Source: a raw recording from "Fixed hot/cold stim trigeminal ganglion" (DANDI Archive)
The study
Larval zebrafish expressing a nuclear calcium indicator in neurons were imaged by two-photon microscopy while flowing water was warmed and cooled in a fixed sequence. The target is the trigeminal ganglion, which holds the somatosensory neurons of the head; the archive description also names the lateral hypothalamus.

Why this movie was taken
It is one of many recordings, with several planes per fish, each with its own run of the sequence; it was not chosen for what it shows. Fish 98, 6 days post fertilisation, nac -/-; Elavl3-H2B:GCaMP6s; plane index 0. Nuclei brighten as calcium rises. Single panel, no structures labelled; neighbouring brain and ganglia may be in the field. 198 frames, each averaging 5.4 s, cover 0-1073 s, so brief events are blurred. Pixels 0.434 µm (field about 167 µm). Fixed contrast, light smoothing; no motion or bleaching correction. Sideways or depth shifts can mimic activity. Main temperature steps: about 24 °C at start; cooled to 19 by 79 s; back to 24.5 by 105 s; warmed in two steps to 29.7 (170 s) and 32.6 (224 s); about 31 until 324 s; 18-19 from 416 to 511 s; 24-25 from 542 to 628 s; 31 by 664 s; 25 by 809 s; 18-19 from 924 to 981 s; 28 by 1016 s; 25 at 1052 s; 30.8 at end.

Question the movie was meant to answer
Does the fluorescence of individual nuclei change with water temperature, and if so which nuclei, when, and in which direction?

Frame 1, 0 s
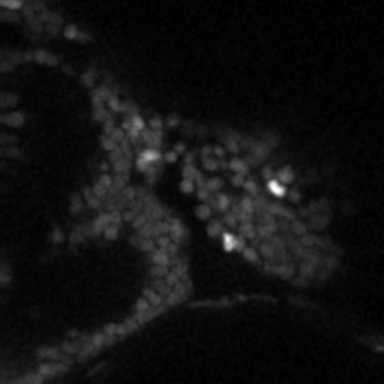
This plane probably cuts through the side of the larval brain and, across a dark gap, a separate cluster of rounded nuclei that I take to be the trigeminal ganglion, though nothing is labelled and part of the cluster could belong to a neighbouring ganglion. Trigeminal neurons send one branch into the skin of the head and another into the hindbrain. In other work, some of them carry heat-gated channels such as TRPV1 and TRPA1, while others respond to touch or chemicals. Opening such channels depolarises the cell and calcium enters. Here H2B:GCaMP6s reports the calcium that reaches the nucleus, a slow, smoothed record of firing. The temperature sequence will test which neurons follow warmth, cold or the change itself, and whether brain neurons share the response.

At about 24 °C most neurons in both tissues look quiet, with dim, fairly even nuclei. Two nuclei or tight groups in the ganglion, one on its brain-facing edge and one near its outer side, are far brighter, and a few at the brain's lateral margin are moderately bright. They may be tonically active at this temperature, but high expression or unhealthy, calcium-loaded cells would look the same in one frame. Their behaviour during the cooling to 19 °C should help separate these.

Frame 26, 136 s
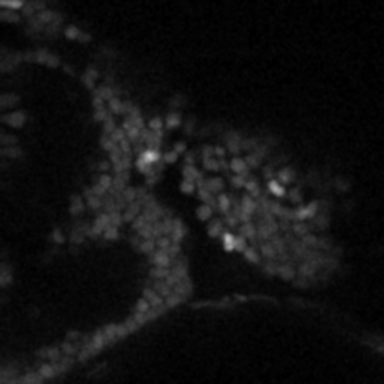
A small subset of ganglion neurons fires more as the water cools, then quiets on rewarming. By 65 s, late in the fall to 19 °C, calcium has risen in the outer bright nucleus and its two neighbours, the bright nucleus on the brain-facing edge, a previously dim nucleus near that edge, and one in the gap beside the brain. Most neighbours keep their brightness and position, so a depth shift is unlikely. The near-edge nucleus is dim again by 93 s, while the others decline more slowly, suggesting transient and sustained cold responses, though one cooling cannot prove either. The cold transducer is unknown; teleost fish lack TRPM8, mammals' main cold channel (PMC8857925).

The outer bright nucleus ends below its starting level, consistent with warmth suppressing tonic firing, and both initially bright nuclei now look responsive rather than simply calcium-loaded. A different nucleus near the outer margin is bright by 114 s, after rewarming, and stays so at 136 s: a candidate warming-responsive neuron. Most brain nuclei change little, but a few in the thin brain strip brighten at 76-82 s, at the coldest point, and one near the brain's outer edge rises more slowly through the cooling.

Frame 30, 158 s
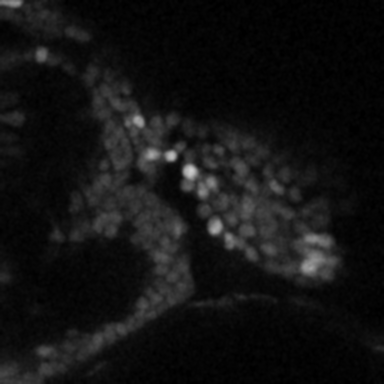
Warming toward 29.7 °C now recruits a new set of ganglion neurons, nearly all at once. At 147 s they are quiet; by 153 s, at about 27.5 °C, calcium has risen in a group at the ganglion's outer tip, in a large nucleus on the brain-facing edge, in a small one in the gap, and more weakly in a pair near that edge. Another edge neuron joins by 158 s. Such staggered onsets probably reflect differing heat thresholds or skin locations. In other work, zebrafish trigeminal neurons that carry TRPV1 are activated increasingly from about 28 °C (PMC4294643), so it is a plausible transducer, untested here. Most neighbours hold position, arguing against a wholesale depth shift, though the tip's streaked outlines leave local movement possible.

The earlier warming candidate near the outer margin fades by 147 s as heating continues, so it is not simply warmth-driven. The originally bright edge nucleus drops by 158 s, perhaps suppressed by warmth. A few lateral brain neurons also brighten, possibly relaying this input.

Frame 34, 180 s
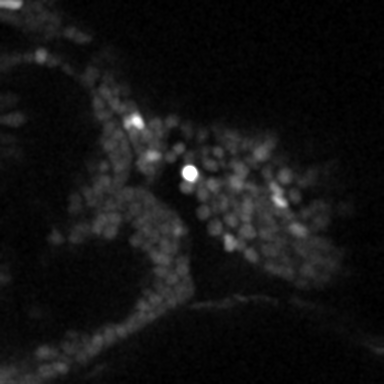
Ganglion responses to warming now separate into brief and sustained ones. Between 158 and 163 s calcium falls sharply in the tip group, the large edge nucleus and the small gap nucleus, although the water is still nearing 29.7 °C. These cells may signal the rate of warming, or their channels may desensitise. The tip group fades over about two frames, a plausible pace for nuclear calcium, but the large nucleus is at baseline within one frame while nuclear outlines change, so a small depth shift may hasten its fall. The shared, short burst also coincided with streaking at the tip, so touch neurons driven by a movement of the fish are a serious alternative, weakening my earlier threshold explanation.

The edge neuron that joined at 158 s instead climbs to display saturation by 163 s and stays there through 180 s, making it the best candidate yet for a sustained warmth sensor. An upper-outer nucleus brightens by 169 s, and others near the outer margin follow abruptly at 174 s, perhaps with higher thresholds. A lateral brain pair also rises and holds, consistent with warmth-driven input reaching the brain, though no connection is visible.

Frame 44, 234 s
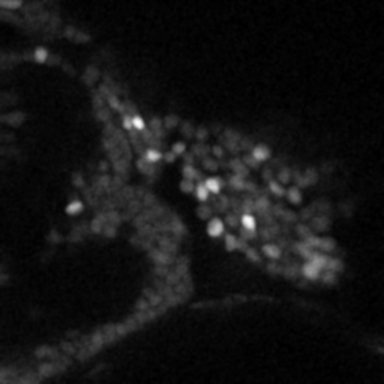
Calcium rises in further ganglion neurons as the water dips from 29.7 to 28 °C by 195 s and then climbs to 32.6 °C, and early responders drop out. The saturated edge neuron stays bright through the dip to 202 s, but is falling by 207 s and dim by 218 s while the water is warming again. This argues against my reading of it as a sustained warmth sensor; adaptation, channel desensitisation or a self-limited burst fits better. Its near neighbour rises from 207 s, and an interior neuron is bright by 218 s, above 31 °C, and holds, consistent with higher thresholds.

At 234 s, about 10 s after the peak, the tip group and the large edge nucleus active at 153 s fire together again, with several other neurons. Recurrence in hot water makes a heat drive more plausible, but the late timing fits warming rate less well, and touch from a heat-evoked movement could produce the same pairing. A medial brain neuron brightens from 223 s and the lateral brain pair regains brightness, perhaps reflecting heat-related or motor activity. Unchanged neighbours argue against a general depth shift at 234 s.

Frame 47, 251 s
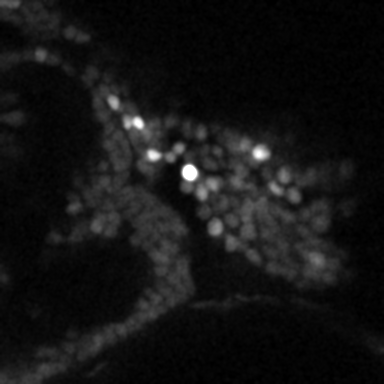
As the water settles from its 32.6 °C peak toward 31 °C, most of the heat-period burst ends, and one ganglion neuron fires strongly. The tip group, the large edge neuron and the medial brain neuron lose much of their calcium signal by 240 s, while the interior neuron fades through 251 s, so its response was not as sustained as I suggested.

A neuron on the brain-facing edge, still dim at 240 s, saturates the display by 245 s and stays there. It sits where the edge neuron burst at 158-202 s, so the same cell is firing again, about 45 s after its first burst faded and without fresh warming. Repeated self-limited firing in hot water fits better than delayed recruitment of a new cell; sensitivity to the slight cooling remains possible, and the coming drop to 18-19 °C should help decide.

The upper-outer neuron climbs by 240 s and holds, making it a candidate for sustained warmth signalling, as does the lateral brain pair. The large edge neuron and one spot in the tip partly recover together at 251 s without rewarming, so temperature alone explains their pairing less well. Shared touch input is possible, as is slight depth movement, though many neighbours are steady.

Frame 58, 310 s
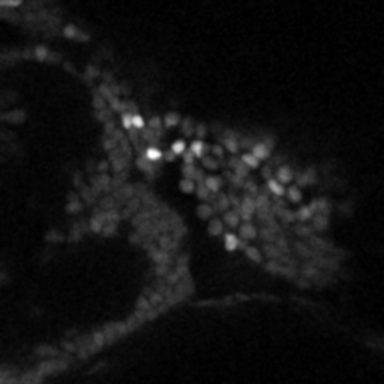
With the water held near 31 °C, the ganglion keeps changing which neurons fire, so calcium here depends on each cell's adaptation and delay as well as on temperature. The edge neuron's second burst stays saturated through 261 s, falls by 272 s and is dim by 283 s, before any cooling to 18-19 °C. It therefore looks like a repeating, self-limited burst rather than a steady warmth signal. The tip spot and large edge neuron also fade by about 272 s, and the upper-outer neuron declines to a moderate plateau, so I now read it as slowly adapting.

Other cells start late without a new step: a neuron in the gap climbs by 283 s and holds, one near the upper-outer neuron brightens at 294-300 s, and one on the ganglion side of the gap switches on at 305 s. Prolonged heating of the skin could recruit them, but so could touch or intrinsic activity. The lateral brain pair and a bright neuron on the brain side of the gap persist, remaining the best sustained warmth candidates; the coming cooling should test them.

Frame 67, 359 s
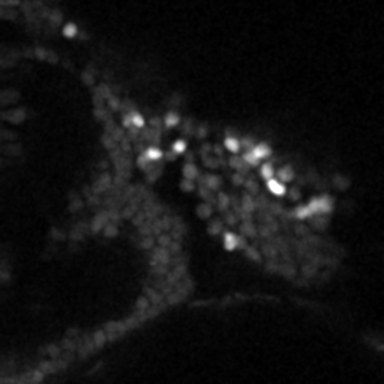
Cooling from about 31 °C now drives a gradual build-up of calcium in a subset of neurons along the ganglion's outer margin. The elongated outer nucleus, the one that responded to the first cooling, rises by 327 s, saturates the display by 338 s and stays there. A neuron nearer the upper edge switches on by 338 s and declines slightly by 359 s, while a neighbour of the outer nucleus, the upper-outer cells and a streak of cells on the outer margin follow over 349-359 s. The staggered onsets suggest differing cold thresholds. The tip group active during heating stays quiet, so these are separate populations.

The brain-facing edge neuron saturates by 327 s and is dim by 359 s, its third burst from the same position; it began as cooling set in but resembles the two bursts in hot water. The cell on the ganglion side of the gap falls silent by 332 s, while the gap neuron stays bright. One member of the lateral brain pair dims, but its partner and the brain-side gap neuron persist, weakening their case as warmth sensors, though nuclear calcium clears slowly. Steady neighbours argue against a general depth shift.

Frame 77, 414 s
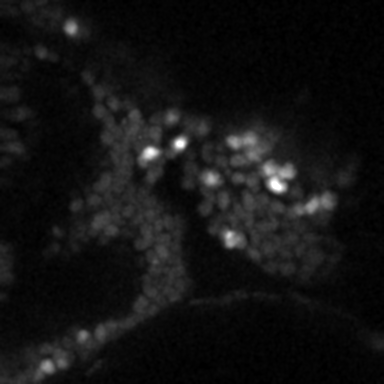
Cooling toward 18-19 °C now sustains some ganglion neurons while others rise and decline, so cold-related firing appears to have both persistent and adapting forms. The elongated outer nucleus stays at or near saturation throughout, making it the strongest sustained cold candidate. Its immediate neighbour peaks at about 370-376 s and falls by 398 s. The upper-edge neuron stays bright to 398 s, then drops by 414 s, while the cell beside it rises by 370 s and largely holds. An interior neuron brightens by 387 s, dips, then recovers, which fits temperature less simply.

The gap neuron strengthens between 376 and 398 s, but its climb began in water near 31 °C, so cooling may add to its drive without being its only cause. Both members of the lateral brain pair fade, the upper one by 376 s and near baseline by 398 s, and the brain-side gap neuron weakens, all consistent with lost warmth drive. A nucleus near the brain's outer edge, rising since about 332 s, peaks around 376-398 s.

At 414 s several neurons in the thin brain strip brighten abruptly together, perhaps in response to cold or movement. The tissue has shifted about 1 µm by then, so a small depth shift remains possible.

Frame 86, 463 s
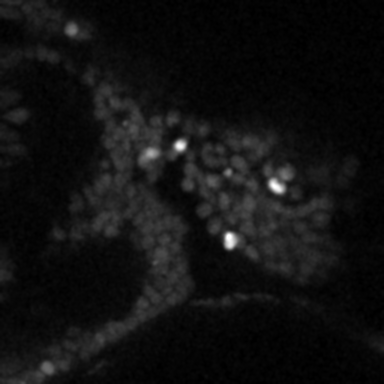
With the water held at 18-19 °C, most cold-recruited ganglion neurons adapt, leaving a few that keep signalling. Calcium ebbs in the outer-margin streak and upper group, largely by 447 s, and more slowly in the interior neuron and the outer nucleus's two neighbours. These cells may report cooling more than steady cold, probably through channel inactivation or falling excitability.

The elongated outer nucleus stays near saturation and only begins to ease by 463 s, so it remains the longest-lasting cold candidate, and the bright gap neuron also persists. The brain-facing edge nucleus that was bright at the start and rose in the first cooling climbs again from about 447 s and saturates by 463 s. It has now risen in both cold periods and stayed lower in warmth, so it too is a cold candidate, though it lags the cooling this time.

The brain strip's burst largely subsides by 430 s, with one cell flickering again near 452 s, fitting a transient event better than sustained cold drive, and the brain-side gap neuron fades gradually. Nuclear outlines change gradually in both tissues, so slow depth drift may contribute to the weaker declines, but hardly to these opposite strong responses.

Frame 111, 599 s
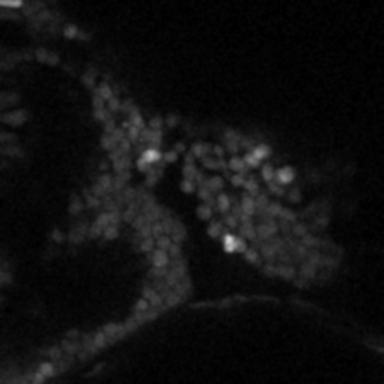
Long cold exposure is silencing its strongest responders, and rewarming to about 24-25 °C recruits others in sequence. Calcium in the elongated outer nucleus falls by 485 s and further by 507 s, and the gap neuron goes dim by 507 s, while the water is still 18-19 °C. Both therefore look like slowly adapting cells rather than the sustained cold sensors I proposed, though a dim nucleus persists at the gap neuron's position.

A neighbour of the outer nucleus brightens by 507 s, before rewarming, and fades by 577 s. During rewarming, a neuron bordering the gap fires briefly around 534 s and lateral brain neurons brighten through 556 s. An upper-outer ganglion neuron joins by 556 s and stays active, then adjacent cells rise by 599 s at steady temperature, suggesting delayed recruitment or intrinsic firing. The brain-facing edge neuron dims by 534 s, then partly recovers at 577-599 s, so cold alone does not explain its activity.

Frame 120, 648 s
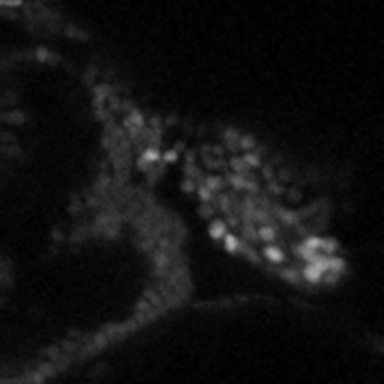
Warming from about 25 toward 31 °C recruits a distinct ganglion ensemble almost at once, just after a different set falls quiet. The outer tip group, the large brain-facing edge neuron, two interior neurons and the small gap cell that fired at 153 s are dim at 643 s but bright by 648 s, at about 29 °C. Much of this set matches the cells that fired together at 153 s and again at 234 s. This third occurrence strengthens the case for heat drive, probably through a threshold above about 25 °C or sensitivity to warming rate. However, nuclei across the brain blur in the same frame, suggesting the fish moved, so touch or heat-evoked movement could still contribute.

Earlier, at steady temperature, upper-outer neurons pass activity between them: one falls by 610 s as its neighbours climb, two are near saturation at 615-621 s, and all are dim by 643 s. Self-limited firing fits best, though warming may have hastened the end. The persistently bright edge neuron stays active through this warming onset, so warmth does not simply suppress it.

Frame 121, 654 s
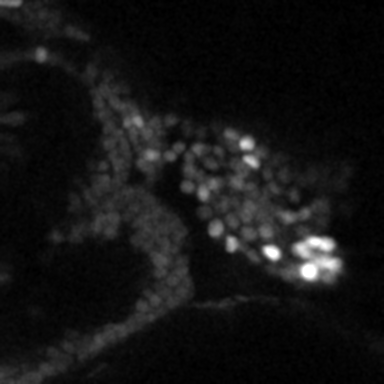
Calcium continues to build in part of the warming ensemble as the water approaches 31 °C. The outer tip group and the interior neuron nearest it reach display saturation, and two upper-outer neurons rise clearly from dim or moderate levels. Nuclei across both tissues are sharp again; refocusing may exaggerate the gain, but hardly explains such selective rises among steady neighbours. The tip's increase beyond the blurred frame strengthens the case for heat drive, since it collapsed soon after its 153 s burst. A brief touch volley still cannot be excluded, because nuclear calcium lags firing.

Other members do not follow. The large brain-facing edge neuron, its bright neighbour and the second interior neuron roughly hold, while the small gap cell and, less strongly, the adjacent brain-side neuron drop. Nuclear outlines differ markedly between these frames, so displacement may have inflated both at 648 s, and the gap cell's rise then is uncertain evidence of heat recruitment.

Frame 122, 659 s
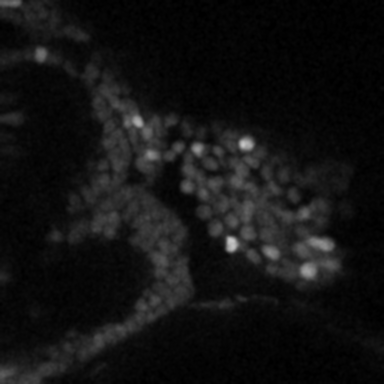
Most of the warming ensemble quiets while the water is still nearing 31 °C, so its response again looks like a brief burst rather than a readout of absolute temperature. Calcium drops in the outer tip group and in the interior neuron nearest it, from saturation to moderate levels, and the large brain-facing edge neuron fades toward its neighbours' brightness. I was wrong to treat the tip's longer rise as setting it apart from the 153 s burst, because it collapses similarly here. Sensitivity to warming rate, channel desensitisation or a touch volley from movement could each explain this.

Of the two upper-outer neurons, one holds and the other falls to near baseline within a frame. That is fast for a nuclear indicator, and some nuclear outlines change, so a small depth shift may exaggerate the losses. It would not readily explain the opposite rises in the large edge neuron's bright neighbour, a ganglion neuron near the gap and a lateral brain neuron, which may be delayed recruits.

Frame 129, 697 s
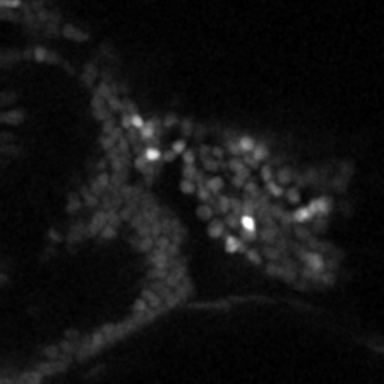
Around 31 °C, neurons that came on with warming have gone quiet and slower or later responders take over. Calcium in the brain-side gap neuron, the one that stayed bright through the first warm hold, builds from 670 s to near saturation by 692-697 s, while the outer-margin streak, one cell and its neighbour, climbs from 675 s and holds. The lateral brain pair is bright again too. Such gradual rises fit delayed heat recruitment or summed firing better than focus. Two interior neurons instead fire briefly and late: one at 686 s, largely gone by 697 s, then another that saturates by 697 s. The second sits where an interior neuron fired at 218-240 s, so it has now burst in both hot periods, with heat-permitted bursting more likely than chance firing. The upper-outer neuron and the brain-facing edge neuron decline slowly, probably adapting.

The tip group, its interior neighbour and the ganglion neuron near the gap lose most of their remaining signal between 659 and 664 s. Nuclear outlines barely change between these frames and the fall takes a few seconds, close to what nuclear calcium clearance allows, so the end of a short neural burst remains the simplest reading.

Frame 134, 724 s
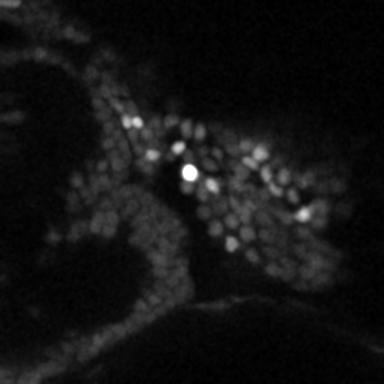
One ganglion neuron's short burst ends and another fires strongly without any temperature step: the water is still held near 30.5 °C. The interior neuron that saturated by 697 s stays bright at 703 s, then loses most of its calcium signal by 708-714 s, a smooth decay of several seconds that nuclear calcium clearance can explain. The brain-facing edge neuron that burst three times between 158 and 343 s is dim at 714 s, saturates by 719 s and holds; an interior neuron close to it rises from 714 s and peaks at 719 s. Neighbours barely change as they switch on, so these rises are probably real firing. The edge neuron's return, about 70 s into warm water, fits delayed or heat-permitted bursting better than a response to cooling, which has hardly begun.

One upper-outer neuron fades by 719 s, probably adapting, while its partner persists. At 724 s many nuclei sharpen or newly appear in both tissues, so a depth shift could explain the brain-side gap neuron's fall and the second bright lateral brain nucleus.

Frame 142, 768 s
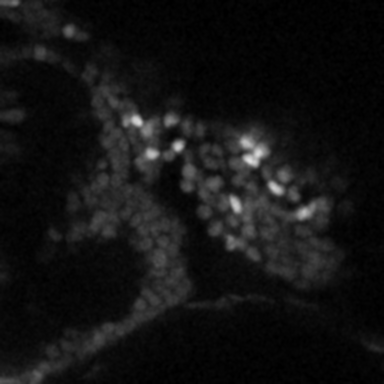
Single ganglion neurons take turns firing in self-limited bursts as the warm hold ends; the water is near 30 °C until about 747 s and falls to 28.5 °C by 768 s. The brain-facing edge neuron stays saturated through 752 s, is well down by 763 s and close to baseline by 768 s, with its nucleus still in place. Loss of heat could have ended this burst, but it lasted about 40 s, like the same cell's earlier bursts. Two adjacent interior neurons alternate: one is weakly active at 730 s and quiets, the second, bright at 697-703 s, fires again from 741 to 752 s and is largely gone by 763 s, while the first returns strongly at 757-763 s, then fades by 768 s. Intrinsic bursting or different skin inputs are more likely than a shared temperature signal, though some swapping could reflect slight depth shifts.

The upper-outer group instead builds gradually from 746 s, three cells being bright by 768 s, and the elongated outer nucleus strengthens too. Similar cells rose during cooling at 349-359 s, so cooling sensitivity is plausible, but the rise began before cooling and they also fired at steady temperature. The second lateral brain nucleus fades by 730 s, as a passing depth shift would predict.

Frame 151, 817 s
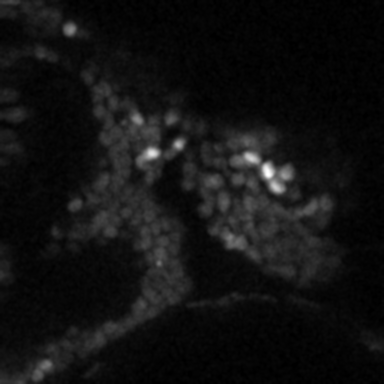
The upper-outer neurons separate as the water nears 25 °C: two fall quiet while a third keeps firing. Of the three bright at 768 s, one loses calcium by 773 s. The uppermost saturates then, fades by 784 s and is near baseline by 795 s. Falling while cooling continues fits adaptation or self-limited bursting, so my suggestion that the group as a whole is cooling-sensitive now looks too broad. The third stays bright throughout. So does the elongated outer nucleus, the cell that rose in the first two coolings, and its upper neighbour rises from about 790 s to near saturation by 812-817 s. These remain cooling candidates, although the outer nucleus began climbing in water near 31 °C; the coming drop to 18-19 °C will test them.

The interior neuron bright at 768 s is near baseline by 784 s, while the gap neuron strengthens through 795-806 s, then weakens. A nucleus near the brain's outer edge that brightened in the last cooling is bright again. At 817 s several nuclei newly appear or change outline in the brain, so slight depth movement may exaggerate the gap neuron's late fall and the neighbour's final jump.

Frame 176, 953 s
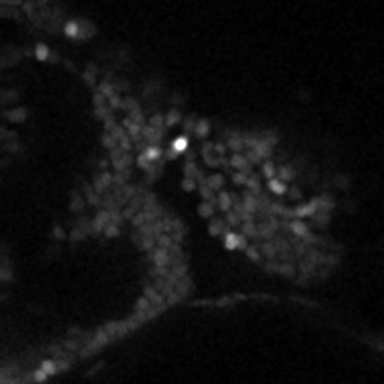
Cooling from about 24 to 18-19 °C recruits the outer-margin neurons for a third time, while the upper-outer group falls quiet. The elongated outer nucleus, dim at 850-866 s, climbs from about 871 s and peaks at 915 s; its upper neighbour saturates near 910 s and its outer neighbour peaks at 926 s. All three lose calcium by 953 s, early in the cold hold, the outer nucleus last. This third rise with cooling strengthens the case that these cells are cold-driven, and the decline in steady cold suggests adaptation rather than sustained cold sensing. The third upper-outer cell is dim by 893-910 s.

The gap neuron also rises from 915 s and saturates by about 940-953 s, but it was active near 31 °C too and is not cold-specific. Several cells dim around 855-861 s and recover by 882 s while the upper neighbour stays bright and nuclear outlines hardly change, so a depth shift alone does not explain this.

A lower outer-margin neuron is bright at 931 s but weaker by 953 s. Neurons in the thin brain strip brighten at 920-942 s, as they did in both earlier cold periods, and a medial brain neuron follows by 953 s, possibly a delayed cold response.

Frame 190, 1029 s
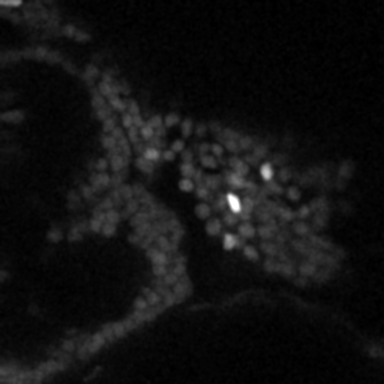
Rewarming from 18-19 toward 28 °C ends the gap neuron's strong activity and recruits two other ganglion neurons. The gap neuron stays near saturation through 980 s, dims by 991 s as warming begins and is near its neighbours' level by 1002 s with its nucleus in place. That timing strengthens the case for cold drive, although in the previous cold hold it went quiet before rewarming.

The elongated outer nucleus fades as its outer neighbour brightens at 964-980 s, then that cell also quiets by 991 s. An interior neuron, unremarkable at 1002 s, saturates by 1019 s and holds; it is the cell that burst at 686 and 757-763 s, so warmth may permit its firing. The outer nucleus's upper neighbour also builds to 1029 s, although it rose in all three coolings, so it responds to more than cold. The earlier warming ensemble shows no clear joint rise despite this fast warming, weakening warming rate alone as its trigger; 28 °C may be too cool.

Several lateral brain nuclei brighten briefly around 991 s, but the warm-linked lateral pair stays weak at 28 °C. Outlines change across both tissues by 1002 s, so depth shift may explain the loss of bright brain nuclei.

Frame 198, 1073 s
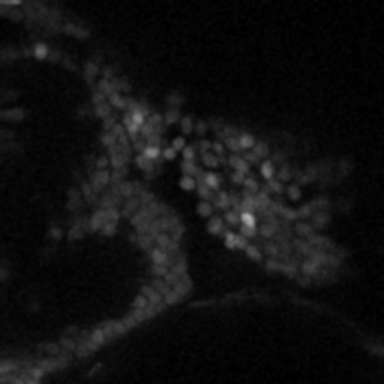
The two ganglion neurons I proposed as warming responders part ways as the water cools from 28 to about 25 °C, then warms again to 30.8 °C. The saturated interior neuron weakens by 1035 s and is near baseline by 1046 s, consistent with lost warmth drive or the end of a self-limited burst, and this second warming does not revive it by the end. The outer nucleus's upper neighbour instead peaks at about 1046 s, as the water nears 25 °C, then declines and drops by 1073 s during rewarming, so its rise fits cooling better than warming.

The adjacent interior neuron switches on between 1068 and 1073 s while most neighbours are steady. It sits where a neuron burst at 218-240, 697-703 and 741-752 s, so it has now fired in every period that passed 30 °C and clearly in none below, making it one of the best warmth candidates. Lateral brain neurons brighten from 1057-1068 s and a ganglion neuron at the upper edge from 1057 s; both hold, probably warmth-related but perhaps spontaneous. The earlier warming ensemble shows no strong joint burst even near 31 °C, weakening a fixed heat threshold, though nuclear calcium may lag past the recording's end.

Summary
Trigeminal neurons carry signals from head skin to the hindbrain, and firing raises nuclear calcium. In this probable ganglion, small subsets took turns responding, and most bursts ended before the temperature changed back. Cooling raised calcium in the elongated outer neuron and its neighbours by 65 s, again from 327 s and again from about 871 s; the outer neuron stayed near saturation until about 463 s, then fell while the water was still cold. Warming recruited a tip, edge and interior group at 153, 234 and 648-654 s, but with no strong joint burst near the end. One brain-facing edge neuron burst repeatedly in hot water, at 158-202, 245-267, 321-343 and 719-757 s, and one interior neuron at 218-240, 697-703, 741-752 and 1073 s. Other neurons switched at nearly steady temperature, around 599-621 s. A lateral brain pair was bright in both long warm periods, and neurons in the thin brain strip brightened in all three cold ones. Adaptation, channel desensitisation, touch and intrinsic bursting could all contribute. The tissue drifted about 2 µm in plane and nuclear outlines partly followed temperature (0 and 599 s match, as do the warmer 251 and 724 s), so depth shifts contribute to slow changes, though they explain strong single-cell bursts poorly.

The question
Yes for a minority of nuclei, with limits. Some changed far more than steady neighbours during temperature changes, while most changed little. The best cold candidates are the elongated outer nucleus (65, 327-338 and 915 s) and the originally bright brain-facing edge nucleus (60-87 and 447-507 s, weaker in the third cold period). The best warm candidates are the tip and edge group (153, 234, 648-654 s) and the interior neuron that fired in each period above 30 °C. In three other planes of this fish the tip region fired again around 220 s, and in one also at 665 s without general blurring, supporting heat drive. The lateral brain pair followed temperature most closely (correlation about 0.8, also in another plane) but stayed weak at 28 °C late on, and its brightness is partly tied to depth. The gap neuron strengthened in two coolings but began climbing in warm water. Movement, focus shifts and spontaneous firing prevent firm classification.

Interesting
1. The brain-facing edge neuron burst four times from one position, each lasting about 20-45 s and starting above 28 °C. Heat may permit bursting that the cell itself ends. Recurrence is fairly secure, the mechanism is not: a nucleus at the matching position in another plane also fired near 450 s in 18 °C water. Vary warm-hold duration independently of cooling, and image the same cell at constant temperature.

2. The warming ensemble fires together, at 648 s in a blurred frame, yet builds further once the image is sharp. It may contain heat sensors that trigger movement, or touch neurons driven by it. Confidence in heat drive is moderate. Record tail movement while imaging a volume, then compare paralysed fish, gentle touch, and TRPV1 or TRPA1 mutants.

3. Neighbouring neurons alternate in self-limited bursts, including upper-outer cells at 599-621 s and interior cells at 686-768 s. This could reflect intrinsic bursting or different skin inputs; some swapping may be focus. Confidence is moderate for changing activity, low for cause. Image at constant temperature with depth correction and faster cytoplasmic calcium or voltage indicators.

